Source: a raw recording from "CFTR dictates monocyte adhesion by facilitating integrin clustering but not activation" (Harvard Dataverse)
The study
The authors ask how the chloride channel CFTR, mutated in cystic fibrosis, bears on monocyte adhesion and on integrins. Flow-chamber recordings were made on three days, with or without the chemokine CCL2 and with 0, 10 or 50 µM CFTR inhibitor.

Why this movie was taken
It is one of many fields recorded to compare monocyte behaviour under flow between conditions. This one has CCL2 and 10 µM inhibitor (compound and timing not recorded); no addition during the movie is recorded. The paper describes a chamber coated with P-selectin and ICAM-1. Monocyte source is not recorded for this assay (human blood elsewhere in the study). Greyscale is transmitted light with DIC-like relief; nothing is labelled, so integrins cannot be seen. Dark bands at top and bottom appear to be channel walls. Flow runs right to left (inferred); shear stress and time since flow began are unknown. 512 x 512 px, about 0.97 µm per pixel (inferred); 30 raw frames, 0.1 s apart (inferred), 0 to 2.9 s, without registration. 'Adherence' names the assay, not each cell's behaviour.

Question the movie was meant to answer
Under flow, which monocytes stay in place and which move, how, and how fast, over these 3 s?

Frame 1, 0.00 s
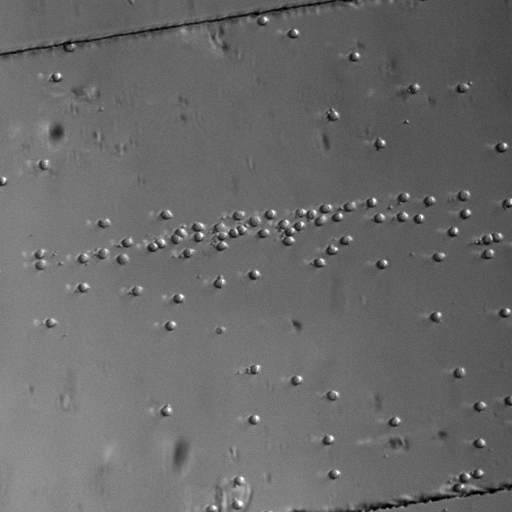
Monocytes lie on a chamber floor coated with P-selectin and ICAM-1, a stripped-down version of an inflamed vessel wall, with flow passing over them. In leukocytes generally, PSGL-1 on microvilli forms fast, short-lived bonds with P-selectin. Flow breaks these at the rear of the cell as new ones form at the front, so the cell rolls slowly. CCL2 acting through CCR2 can switch β2 integrins (LFA-1, Mac-1) to a high-affinity state, within a second or less for some chemokines, and also gather them into clusters; their binding to ICAM-1 then stops the cell. In other work, monocytes lacking CFTR activated these integrins but clustered them poorly (PMC13685610). The experiment asks whether a CFTR inhibitor alters the balance between rolling and arrest. It cannot show integrin affinity or clustering, only how cells move.

Dozens of monocytes, each roughly 10 µm across, already lie in focus at the floor. Many crowd into a band along mid-channel, probably because more cells were delivered there or because captured cells helped catch others. Nearly all are round and compact, with no flattened lamellae, so they have not visibly spread; that fits rolling, recent arrest or simply passing close to the surface. Some carry small attached particles, possibly platelets or debris. The pale smear downstream of many cells is probably optical, since membrane tethers would trail upstream. One frame cannot separate rolling from arrested cells.

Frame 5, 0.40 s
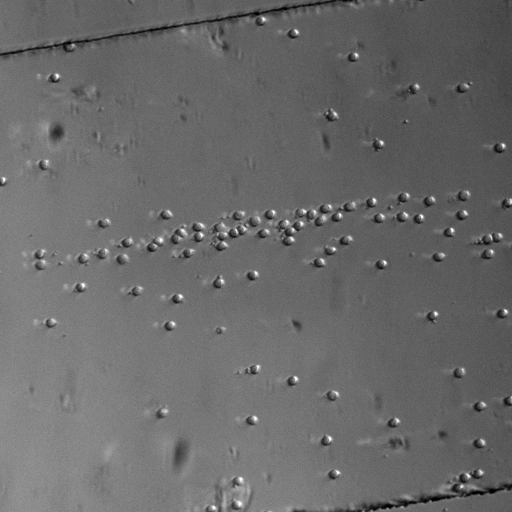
The monocytes now separate into two groups. Most, including nearly the whole mid-channel band, hold their positions for 0.4 s against the flow, so their bonds to the floor carry the drag. A minority creep downstream: the fastest shift about 3-4 µm, or roughly 8-10 µm/s, while others manage about half that. Several movers lie outside the crowd, but one or two within the band also advance past neighbours that stay put.

Such slow, graded motion fits rolling on P-selectin, since cells flowing freely near a wall usually travel much faster, though the shear here is unknown. One of the fastest movers, below the band, supports this: a small particle emerges at its edge as it advances, suggesting that the cell is turning.

The stationary cells could be held by ICAM-1-bound integrins or be pausing on selectin bonds; 0.4 s is too short to tell. No mover clearly arrests, and no stationary cell clearly detaches.

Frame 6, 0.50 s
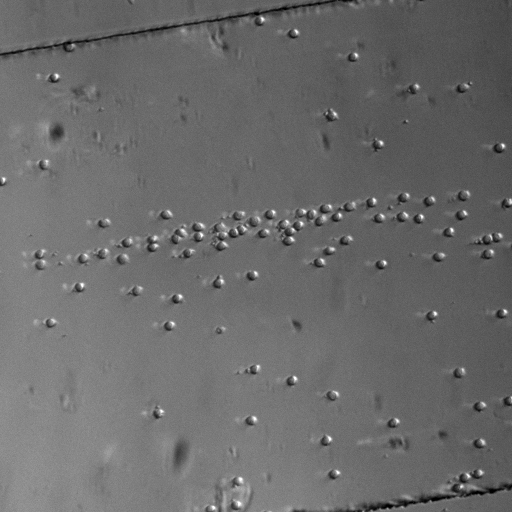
Two monocytes jump several micrometres while most of their neighbours hold, so speed is very uneven between cells. In the left part of the band, one cell advances about 6 µm in 0.1 s (roughly 60 µm/s) and swings sideways around a stationary cell, ending beside it. The sideways path suggests that contact with the neighbour steered it. That neighbour does not budge, so its anchorage withstands both flow and any push.

Well below the band, an isolated cell moves about 4 µm (roughly 40 µm/s) and comes into sharper focus. A small particle on it becomes clear, so it may be turning or settling closer to the floor. Both jumps are far faster than the earlier creep and probably reflect the loss of a few load-bearing bonds, with selectin bonds the likeliest, or brief travel without any.

Several scattered cells shift by only about 0.5-1 µm, consistent with slow rolling. Neither fast cell has yet been shown to stop.

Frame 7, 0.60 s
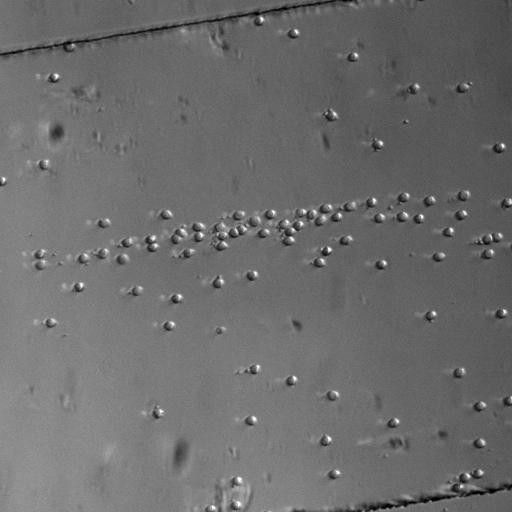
Bond loss and recapture continue to move a few monocytes in bursts while the crowd around them holds. Just below the band's densest stretch, near its upstream end, one monocyte advances 2-3 µm (roughly 25 µm/s) while the cells on either side of it stay put. Its outline goes from oval to rounder and crisper and a small bright particle now stands at its downstream edge, so it probably turned as its attachments shifted, though a small focus change could sharpen the outline too.

The cell that swung around its neighbour in the downstream part of the band has not arrested. It moves on about 2 µm (roughly 20 µm/s), slower than its last step, so new bonds have probably begun to brake it. The anchored neighbour still does not follow. The particle-bearing isolated cell below, the other jumper, now barely moves, but 0.1 s cannot distinguish a selectin pause from integrin arrest.

Several scattered cells creep about 0.5-1 µm, again consistent with slow rolling.

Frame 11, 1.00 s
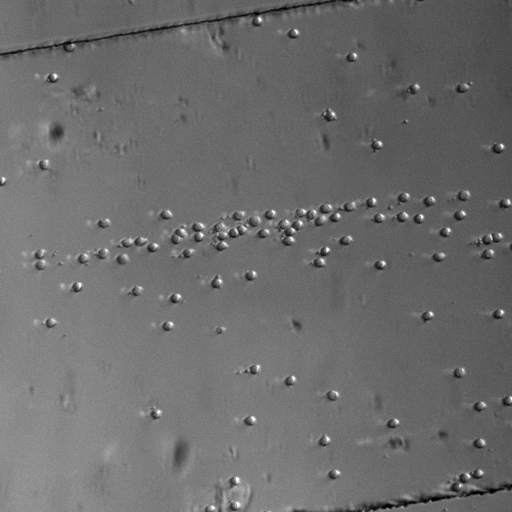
The monocyte that swung around its anchored neighbour loses its hold again, then is caught a second time. It advances about 9 µm between 0.60 and 0.80 s (roughly 45 µm/s) and is blurred midway, from fast motion or brief lift off the floor. It then slows sharply, shifting only 1-2 µm over the next 0.2 s, close behind another stationary cell. The braking inferred at 0.60 s therefore did not last. New P-selectin bonds, contact with the downstream cell or both could explain this second slowdown; it is too early to call it integrin arrest.

Scattered monocytes meanwhile creep 1-3 µm in 0.4 s (about 3-8 µm/s) without large jumps, as expected when selectin bonds break and re-form in turn. On one mover low in the chamber, attached particles shift toward its downstream side, consistent with rolling.

Most of the band holds, making firm adhesion more plausible, though long selectin pauses remain possible.

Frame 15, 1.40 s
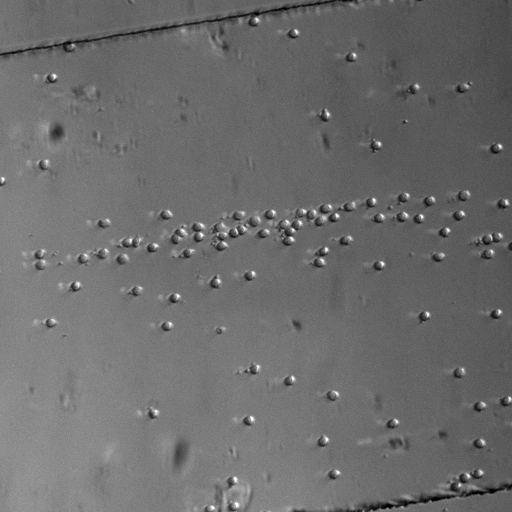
Rolling continues at the edges while the band stays anchored, as expected if scattered monocytes are trading short-lived selectin bonds. The quickest of these, an isolated particle-bearing cell above the band, speeds up about threefold, advancing about 5 µm in 0.4 s (roughly 12 µm/s) in small steps, so fewer bonds may be holding it back. Its attached particles change position around its edge, which suggests that the cell is turning rather than sliding. Several others, including one beside the upper wall and one below the band, move 2-3 µm, or about 5-8 µm/s, without a large jump.

The twice-caught monocyte in the downstream part of the band closes another 3-4 µm and now abuts the stationary cell downstream. Its 1.00 s slowdown was therefore not a lasting arrest. The neighbour holds, so contact may now help block the mover; its narrower outline could reflect tilting, compression or overlap.

Most band cells have now held for 1.4 s. Integrin-mediated arrest becomes more plausible for them, but the movie cannot identify which bonds hold them.

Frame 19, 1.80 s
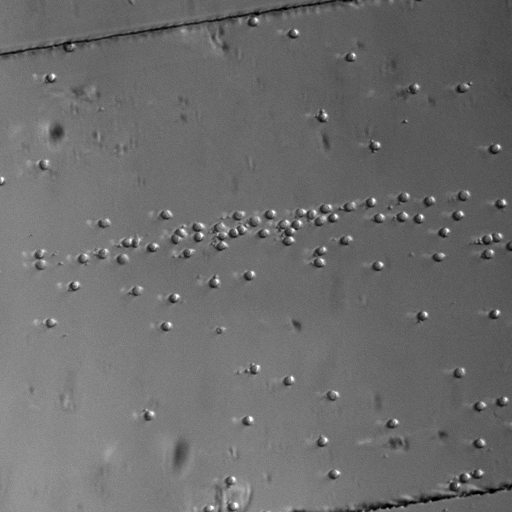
Rolling continues without any large jumps, so over this interval the mobile monocytes appear to renew their bonds fast enough to stay braked. The two quickest, an isolated cell well below the band and another low in the chamber at the upstream edge of view, each advance about 4 µm in 0.4 s (roughly 10 µm/s). On the former, attached particles shift around the edge, again suggesting that the cell turns. The particle-bearing cell above the band slows to about half its previous speed, as expected if the number of load-bearing bonds fluctuates.

The twice-caught monocyte scarcely moves against its downstream neighbour. Contact, its own bonds or both could hold it, and 0.4 s is too brief to call arrest. Elsewhere, one of two touching cells just below the band creeps 2-3 µm while its partner holds, so adhesion differs between cells under nearly the same local flow.

Several isolated monocytes also stay put, so crowding is not required for anchorage. Integrin arrest remains plausible for these and the band, but unproven.

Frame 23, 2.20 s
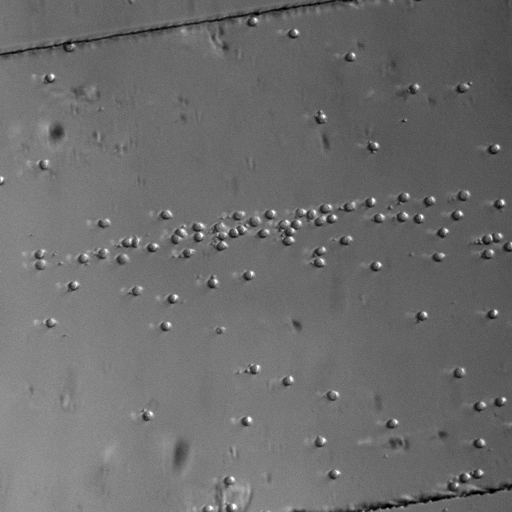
The monocytes keep the same division of labour: those that were rolling still roll, and nearly all of the band still holds, now for about 2.2 s. The fastest rollers have slowed: the isolated cell well below the band drops from about 11 to 4 µm/s. Others speed up slightly, so the typical mover still creeps at about 3 µm/s while peak speed falls by half. The quickest, including the particle-bearing cell above the band and one just below its upstream part, advance only about 2 µm in 0.4 s (5-6 µm/s), and none jumps. Steady, slow movement suggests that P-selectin bonds are being replaced about as fast as flow breaks them. On the particle-bearing cell the particles shift around its edge again as it advances, so it is probably still turning.

The creeping member of the touching pair below the band almost stops, while the twice-caught cell shifts by 1 µm at most. Either could be pausing or held by contact, and neither pause is long enough to show integrin arrest.

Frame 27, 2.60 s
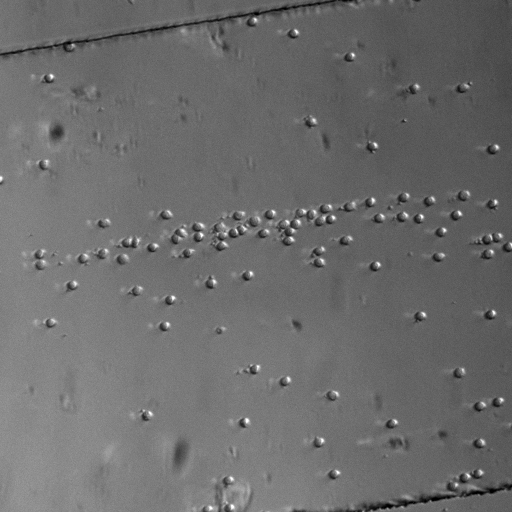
Bond loss and recapture return, showing that the steady rolling at 2.20 s can fail abruptly. The particle-bearing monocyte above the band creeps about 1 µm, then jumps about 6 µm in 0.1 s (roughly 60 µm/s), blurring through fast motion or brief lift. Its next steps shrink to about 3 µm and then 1 µm, as expected if new selectin bonds progressively brake it.

A second monocyte, at the upstream end of the band's upper edge, blurs and then advances about 5 µm in 0.1 s. It then holds for the final 0.1 s, with a particle newly visible on its lower side, so it probably turned as its old attachments failed. This capture is too brief to call integrin arrest.

Other scattered cells roll 1-3 µm. Most of the band, including the twice-caught cell against its neighbour, does not visibly move, so losses remain local to single cells rather than reflecting a general surge in flow.

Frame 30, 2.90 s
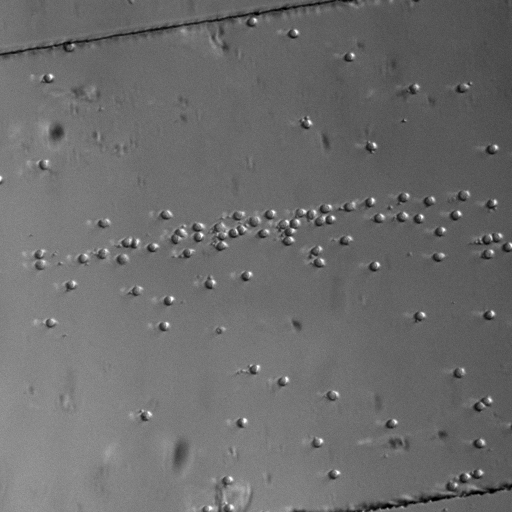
A monocyte low in the chamber, toward the upstream edge of view, loses its hold and is caught beside another cell. It shifts about 1 µm, appears paler and softer, then jumps about 8 µm in 0.1 s (roughly 80 µm/s), the fastest step noted. In the last 0.1 s it moves only about 1 µm and ends touching a neighbour that scarcely moves. New selectin bonds, contact or both could have braked it; arrest is unproven.

The particle-bearing cell above the band is still mobile, advancing about 4-5 µm in 0.3 s while its particles move around its edge, so its earlier braking was partial. The creeping member of the touching pair resumes, moving about 2 µm past its stationary partner; its pause was temporary. Other scattered cells roll 1-2 µm.

Most of the band has held for 2.9 s. Integrin-mediated arrest is the likelier explanation, but longer observation or integrin blockade would be needed to exclude long selectin pauses. CFTR's effect requires comparison with the other conditions.

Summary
Monocytes on a P-selectin and ICAM-1 floor are held against flow by bonds that must carry the drag. Selectin bonds that break and re-form let a cell roll. In other work, CCL2 activates and clusters β2 integrins, which then stop it (PMC13685610).

From 0 to 2.9 s most monocytes, including much of the mid-channel band and several isolated cells, kept their positions. A minority crept downstream throughout, and attached particles changed position around some of them, suggesting that they turned. Creep was interrupted by bursts, probably when load-bearing bonds failed. One monocyte swung around an anchored neighbour at about 0.5 s, jumped again by 0.8 s and was lodged against another cell from about 1.4 s. Around 2.2 s the fastest rollers had slowed and none jumped, though typical creep was unchanged. Jumps returned between 2.2 and 2.6 s, and one of the last cells to jump reached a neighbour by 2.9 s. The cells that jumped slowed again in view, probably on new bonds, on contact with a neighbour, or both. The cells stayed round, with no visible spreading.

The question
The movie answers this partly. About two-thirds of some 95 cells stay within 1 µm over 2.9 s: most of the band's middle and downstream parts, plus isolated cells above and below it. A few creep 1-3 µm. Just over a quarter go farther; these rollers are mostly scattered, but several occupy the band's upstream part. Most rollers travel roughly 4-16 µm (about 1.5-5.5 µm/s), and a few that burst travel 20-27 µm, led by the particle-bearing cell above the band. Bursts reach roughly 25-80 µm/s for 0.1-0.2 s. In two fields of the same day without CCL2 or inhibitor, only about a fifth of cells stay put and most roll. That fits CCL2-driven integrin arrest as the main hold here, but shear may differ between fields, and 3 s cannot separate arrest from long selectin pauses. CFTR's effect needs a comparison with CCL2 alone.

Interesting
1. Two jumping monocytes ended against stationary cells: one was held there for about 1.5 s, the other for only 0.1 s. Anchored cells might capture or shelter others; in other work, L-selectin binding PSGL-1 lets adherent leukocytes catch passing monocytes (PMC6527602). Contact is clear, but the mechanism here is a guess. Test with L-selectin or PSGL-1 blockade and lower cell density, scoring stops beside neighbours against stops on bare floor.

2. The band runs roughly along the flow, with rollers more evident upstream. It could reflect focused delivery, uneven coating or cell-assisted capture. The pattern is clear, its cause unknown. Test by imaging the coating and repeating with dilute cells or a repositioned inlet.

3. Some rollers alternate creep with jumps while their neighbours hold, so failure is local. In neutrophils rolling on P-selectin, the break of a single load-bearing tether gives a forward microjump (PMC4928115); few bonds or patchy ligand could also explain this. I am fairly confident of the bursts, less so of tethers, which are not visible here. Test with membrane-labelled cells and faster imaging at known shear, varied P-selectin density and integrin blockade.

